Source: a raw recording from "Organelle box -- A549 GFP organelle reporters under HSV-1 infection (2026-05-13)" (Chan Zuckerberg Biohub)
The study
Live A549 human lung adenocarcinoma cells, each well carrying one of eight GFP-tagged organelle markers, were left uninfected or given mCherry-tagged herpes simplex virus 1 (HSV-1) at MOI 3 and imaged on a spinning-disk confocal. The collection allows organelles to be compared with and without virus.

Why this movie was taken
It is one of 16 fields from infected well C5; 9 fields of uninfected well D5 are the control. It was not chosen for what it shows and may be uneventful. Top left: GFP-RAB11A (recycling endosomes), a maximum projection that may not span the cells' whole depth. Top right: label-free phase, one plane. Bottom left: the virus's mCherry, which fills infected cells, one plane. Bottom right: Hoechst (DNA), one plane. There are 8 frames, at 0, 3, 6, 9, 12, 15, 18 and 21 h after virus was added; cells can move, divide or detach unseen between them. Scale 0.352 µm per pixel. Contrast is fixed, with gamma 0.7 on fluorescence, and the brightest parts can saturate. Bleaching, drift and focus are uncorrected. Fields of one well may overlap and are not independent replicates.

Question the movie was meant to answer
Do the RAB11A signal, cell shape, nuclei and viral mCherry change over 21 h after virus is added, and if so when and in which cells?

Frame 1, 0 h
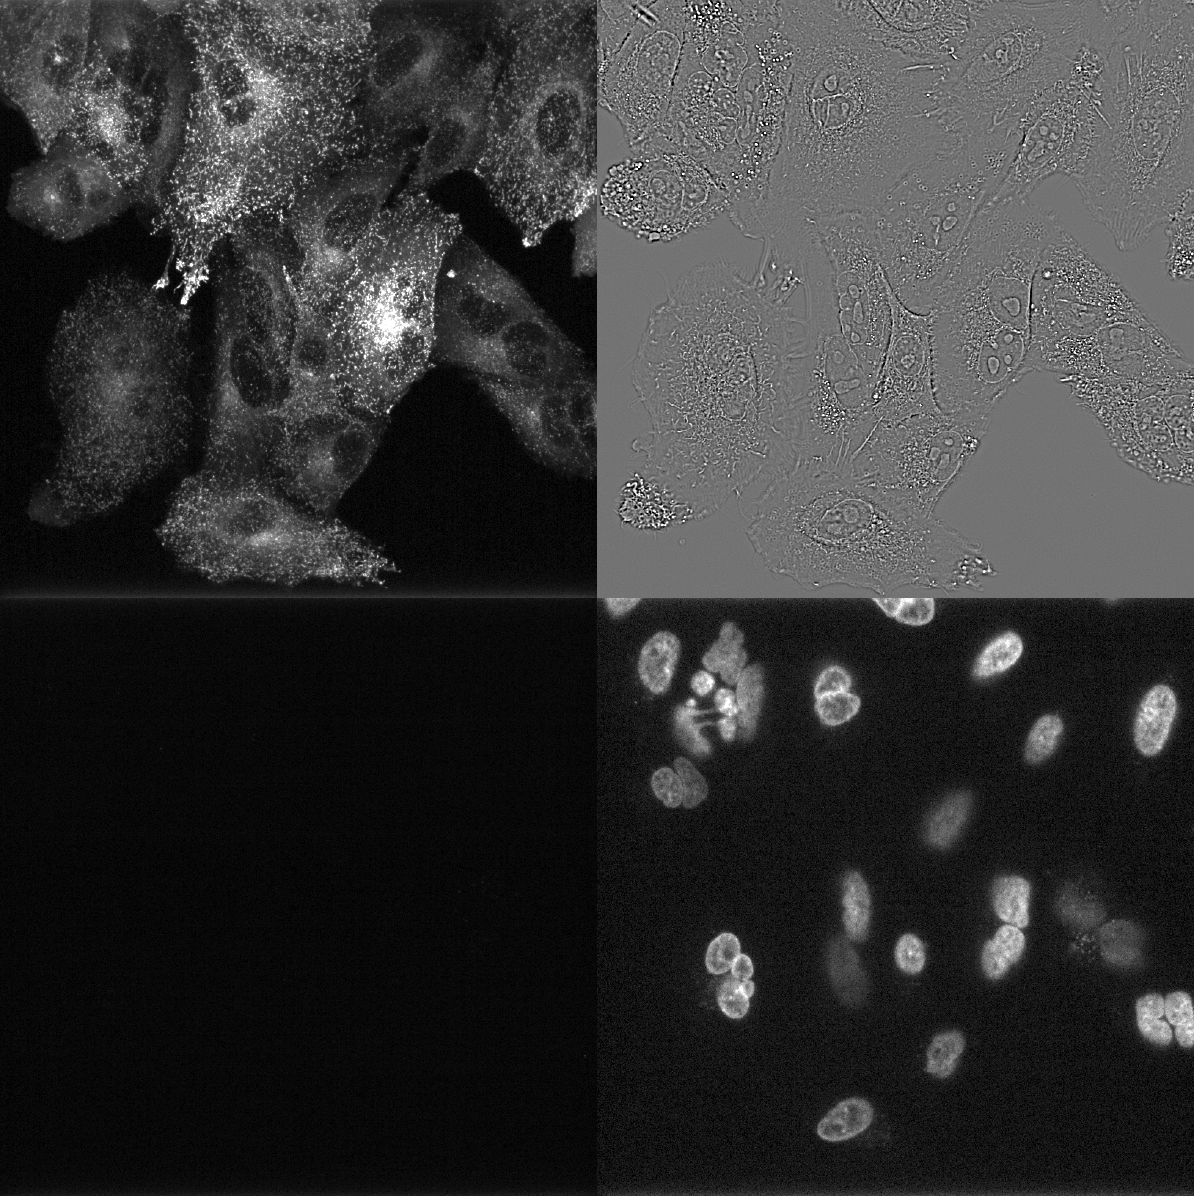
These A549 lung carcinoma cells sort endocytosed receptors and membrane through recycling endosomes. RAB11A, a small GTPase, marks these compartments and, in its GTP-bound form, recruits motors and tethers that return cargo to the plasma membrane. In most cell types they gather near the centrosome and Golgi, with carriers travelling to the periphery. HSV-1 enters, delivers its genome to the nucleus, replicates there and takes its final envelope from cytoplasmic membranes. Other work implicates endocytic and recycling membranes in that step, so the movie asks whether this network is reorganised as viral mCherry rises.

At 0 h no cell shows mCherry above background, as expected before viral genes are expressed; this cannot show which cells have taken up virus. The cells are flat and adherent, in loose islands with open gaps, and phase shows clear nucleoli. GFP-RAB11A level varies widely between neighbours: some cells carry dense puncta out to their protrusion tips, one central cell concentrates them beside its nuclei, and others are dim and diffuse, probably through unequal reporter expression. Several nuclei are already lobed or clustered, and one upper-left group has small round DNA bodies joined by strands, probably from faulty divisions or cell death. These abnormalities predate any viral effect, so each cell must be compared with its own start.

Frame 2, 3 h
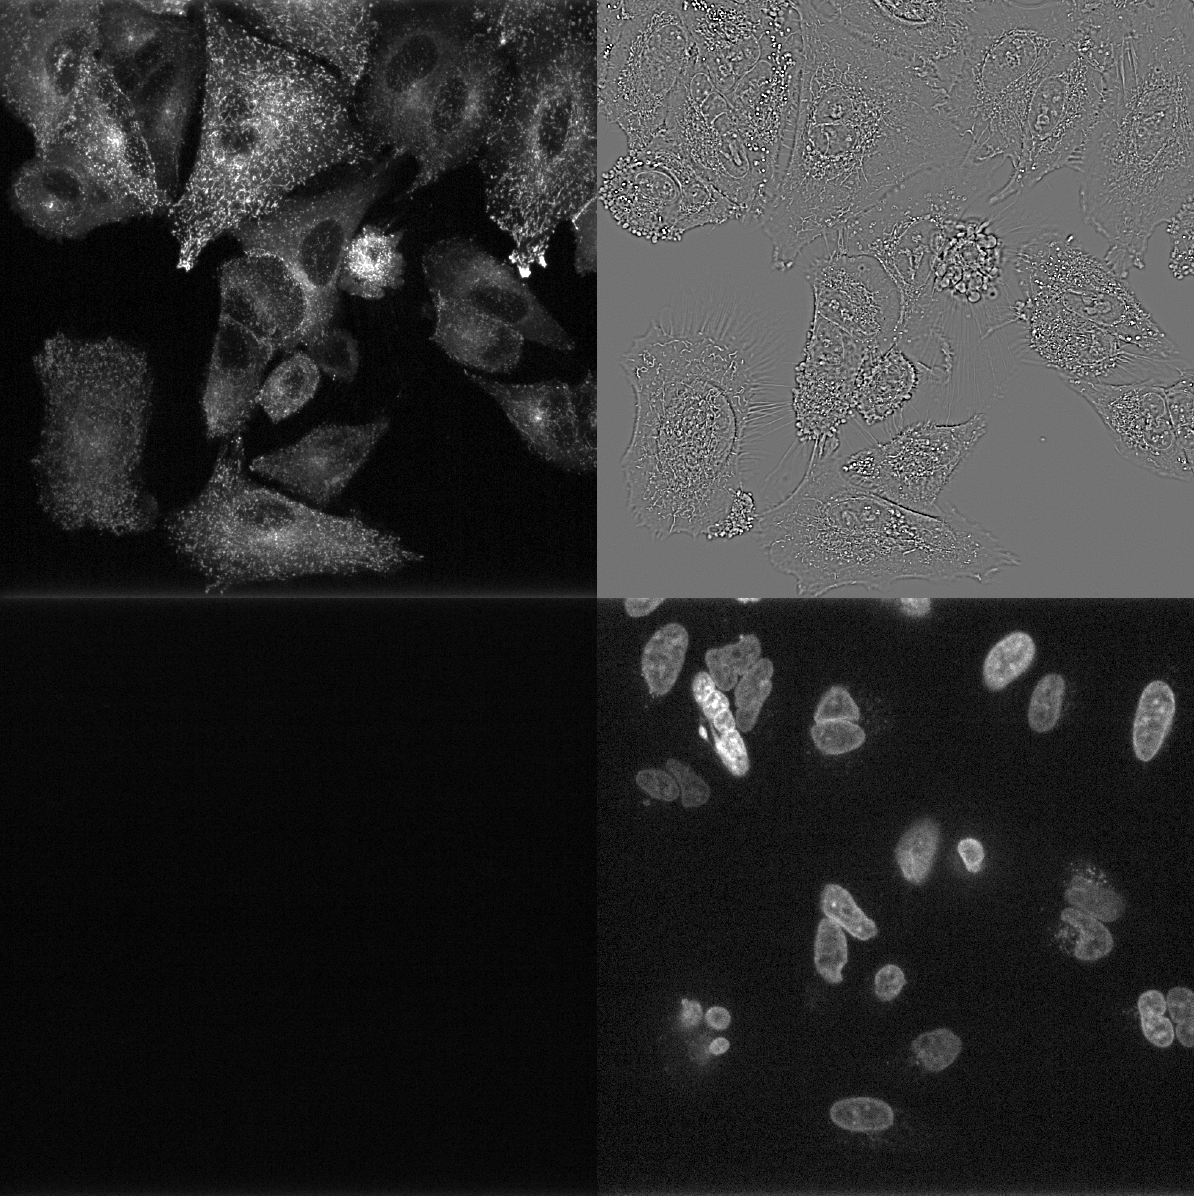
Cells across the island are pulling in and loosening from one another, before any viral mCherry is detectable. The large left-hand cell has narrowed from about 3,200 to 2,600 µm², leaving radial retraction fibres in phase where its margin was anchored, and gaps have opened around the central group and the right-hand pair. RAB11A-bearing cells now cover about 61% of the field, down from 72%, while uninfected fields gained cover over the same 3 h. Handling stress shared by both wells is therefore an unlikely cause; incoming virus or early viral proteins could be altering adhesion and tension, although local motility may contribute.

The central cell with the strongest RAB11A cluster is probably the one now collapsed into a small, heavily blebbed ball, its endosomes packed around one compact nucleus. That suggests detachment or early death; its second nucleus may be out of plane or lost.

In the brightest spread cells, many RAB11A puncta are short rods or tubules. Similar rods were already present at 0 h, with no clear lengthening since, so a burst of tubular recycling carriers is not supported. Their network remains dispersed, with no shared collapse toward the nucleus.

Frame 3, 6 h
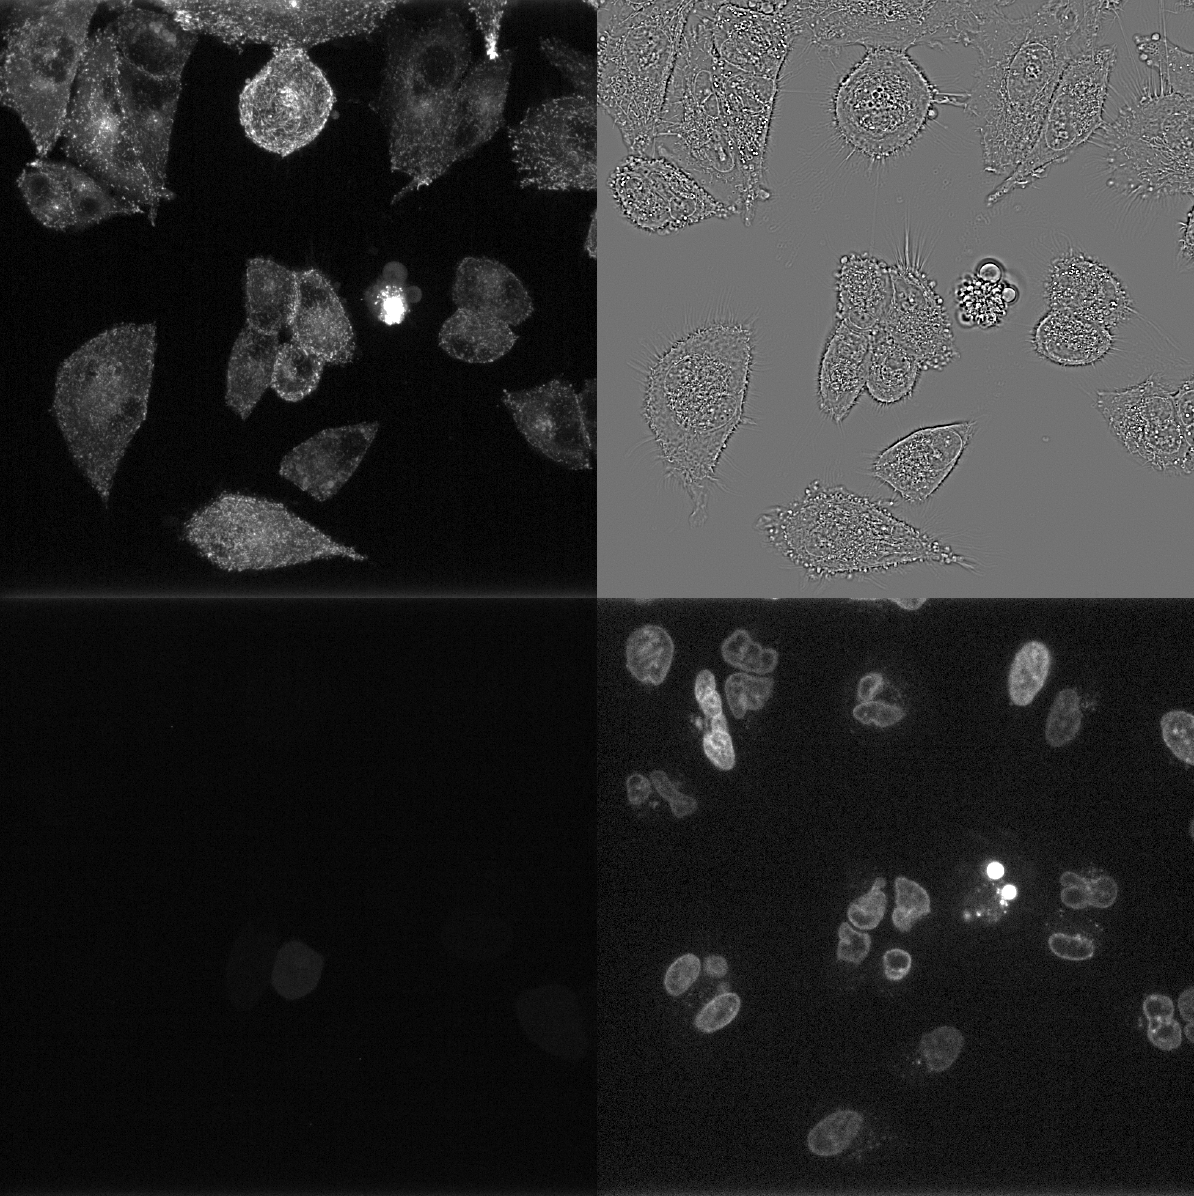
Infection has become visible: viral mCherry first rises above background in the small rounded cell of the central cluster, with fainter signal in its left neighbour, the lower of the right-hand pair and the cell below that pair. Hoechst forms a rim around a dimmer interior in the brightest cell's nucleus, and less completely in the two right-hand expressing cells. This fits early replication compartments pushing chromatin outward, as known for HSV-1 (PMC6832731), though one plane cannot prove it.

Contraction is outrunning the reporter. RAB11A-bearing cells have shrunk from about 61% to 39% of the field while uninfected fields held or gained cover, so the retraction probably belongs to infection rather than handling. The large binucleate upper cell has contracted into a ball with at most a trace of mCherry, still bridged to the cell above; its two deformed nuclei argue against mitosis. The earlier blebbed ball has probably died: its DNA has condensed into bright spheres and it lacks clear mCherry.

RAB11A now outlines the central cells' margins, and the lower spread cell has lost its juxtanuclear focus and become more evenly granular. Recycling endosomes may be redistributing, but thicker, rounder cells would also look like this in projection.

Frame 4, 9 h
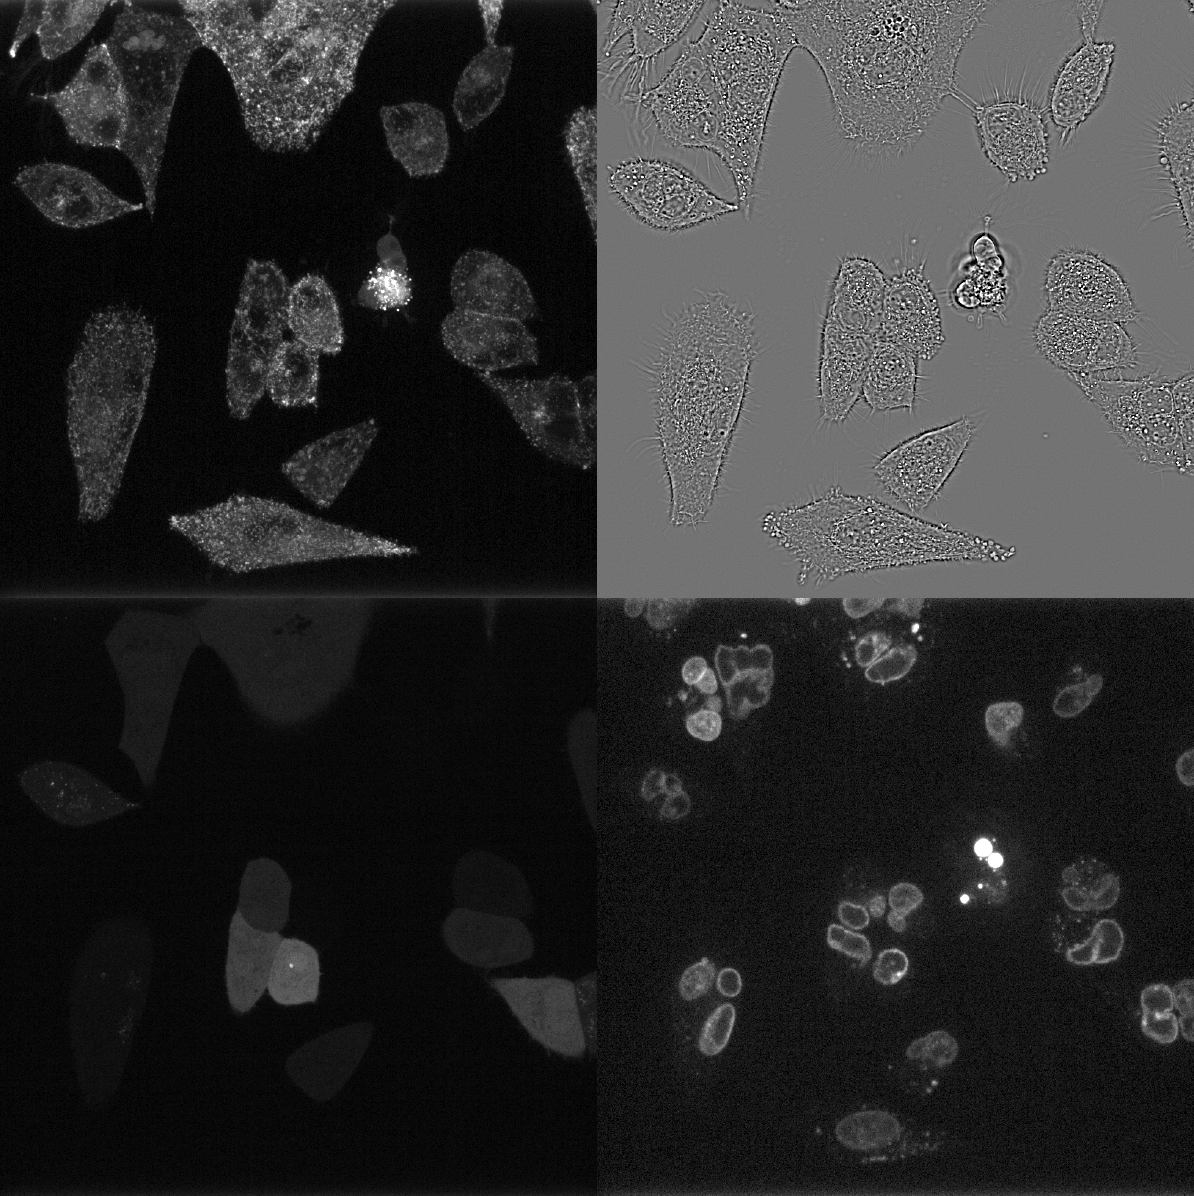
Viral gene expression is now spreading through most of the field, and chromatin changes largely track it. In the central cluster, three cells carry mCherry and have nuclei with Hoechst rims around dim interiors; the fourth lacks clear mCherry and keeps evenly filled nuclear DNA. The large left-hand cell, with only faint mCherry, already has rims in two of its nuclei. Expanding replication compartments would explain this, with chromatin remodelling starting before the reporter is strong. In that cell and the tapered cell above it, mCherry also forms fine granules, partly over the nuclei, so the tagged product is already concentrating at sites while its diffuse pool is small. Sharp mCherry steps between touching central cells argue against fusion there.

Contraction has cut cell cover to about a third of the field, against 83–93% in uninfected fields, but its degree does not follow reporter level cell by cell. The upper ball is gone, and its paired nuclei apparently now lie in a broad, RAB11A-rich sheet with faint mCherry, continuous with the cell above. It probably respread, though fusion with that cell is possible. Two newly contracted upper-right cells still have little or no mCherry.

RAB11A shows marginal puncta in infected central cells, but mCherry-negative cells are also granular, so no infection-specific rearrangement is clear.

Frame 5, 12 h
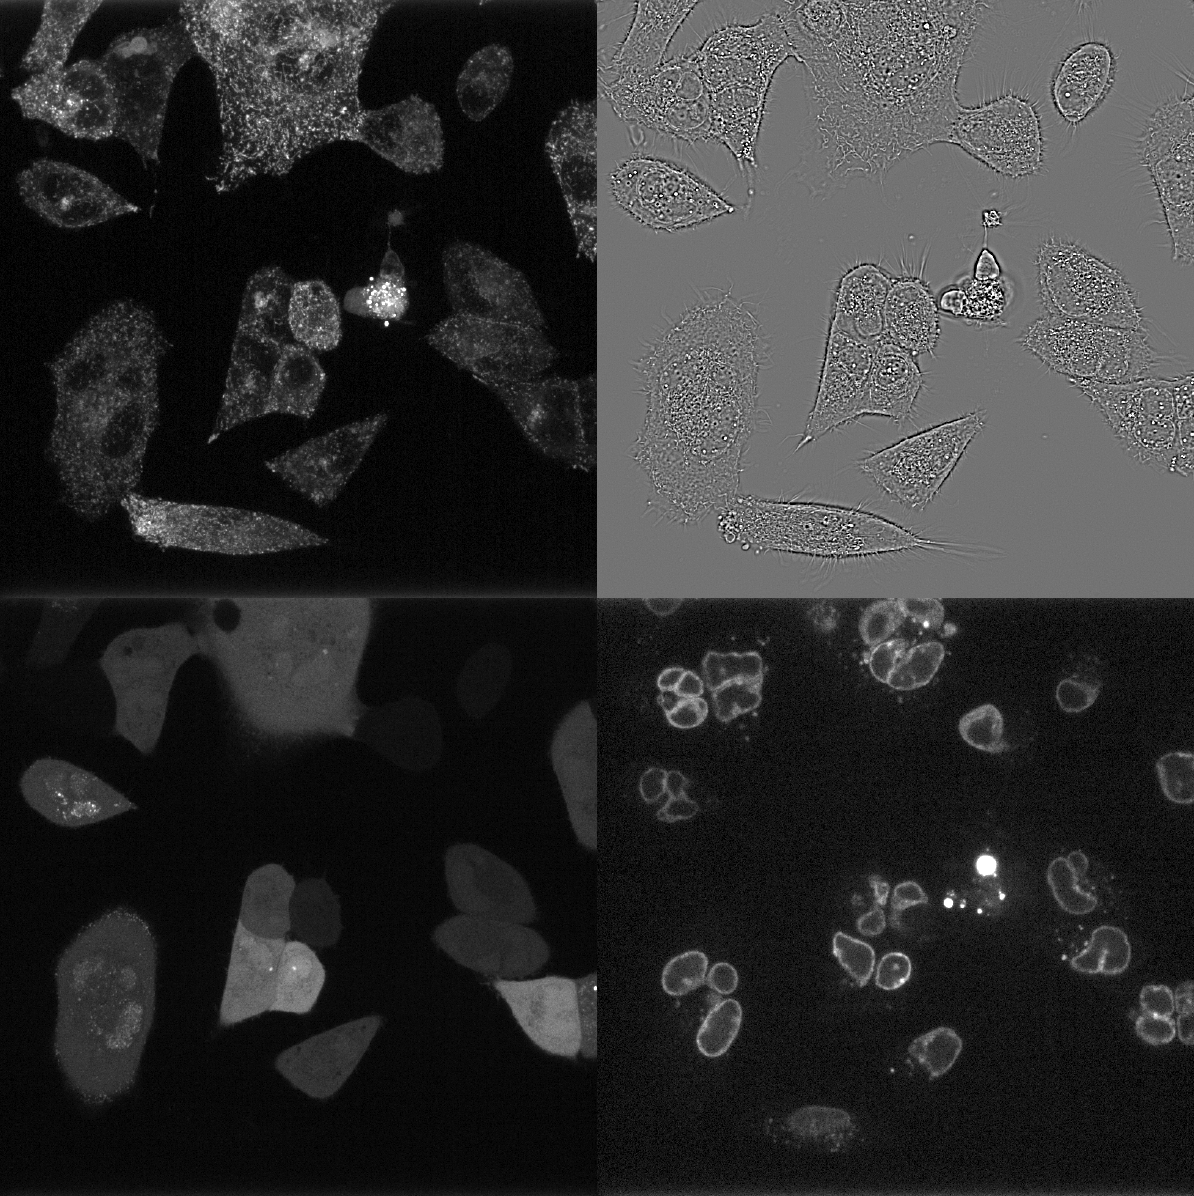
Infection has now reached nearly every cell in view, at different stages. The fourth central cell now has faint mCherry and its nuclear DNA is redistributing into rims; all three nuclei of the large left-hand cell are rimmed too. In the upper-left group, a cluster of small, previously filled nuclei has become rimmed with mCherry barely above background, supporting chromatin change before strong reporter expression. The lower spindle cell is the useful contrast: still mCherry-negative, without a clear rim, and still able to shift and retract its tail.

The mCherry granules over nuclei of the large left-hand cell and the tapered cell have grown more numerous and brighter, and the former now has puncta along its margin. Aggregates or reporter bound to viral structures are possible, but unproven.

The left-hand cell has respread from about 1,500–1,700 to 2,300 µm² and the right-hand pair has also spread, so contraction is partly reversible and does not track viral expression. Cover across the field has barely recovered, though.

RAB11A is gathering beside the nucleus in the tapered cell and the upper-left central cell, as endosomes elsewhere in the tapered cell thin out. The infected upper sheet has short, tubule-like marginal carriers and juxtanuclear accumulations, while other infected cells remain dispersed.

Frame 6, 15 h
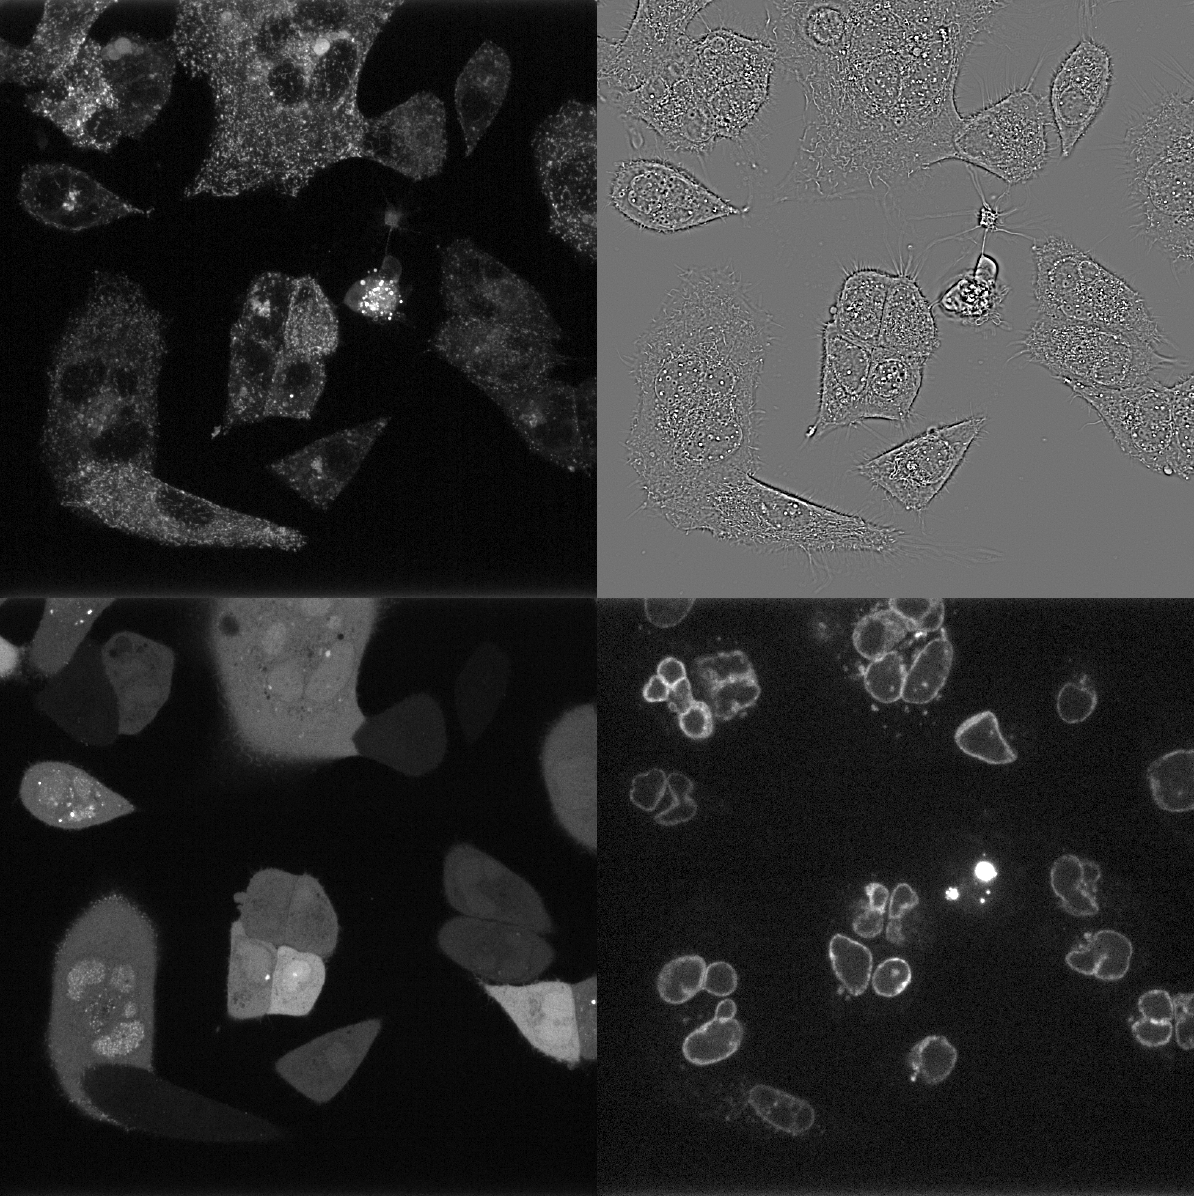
Infection has now reached the holdout: the lower spindle cell has faint mCherry and a Hoechst-rimmed nucleus, having become broader and moved against the large left-hand cell. The upper-left cell with small clustered nuclei, rimmed at 12 h, now has clear though faint mCherry, strengthening the case that chromatin changes before strong reporter expression. The fourth central cell has caught up with its upper neighbour. Their similar mCherry could suggest cytoplasmic mixing, but a visible border and different RAB11A textures argue against full fusion.

In the large left-hand cell, granular mCherry now fills several nuclei and persists along the margin; reporter associated with viral structures or aggregates both remain possible.

RAB11A juxtanuclear foci have tightened in the tapered, triangular and upper-left central cells, probably through altered recycling traffic. In the tapered cell a patch under 7 µm wide now holds about 35% of the RAB11A signal, up from 20% at 12 h, with little change in cell area. It had a looser focus at 0 h, and uninfected cells carry foci too, so infection may be concentrating a normal compartment rather than creating one. Other infected cells remain dispersed. Most cells remain attached, although they still cover only about half their starting area.

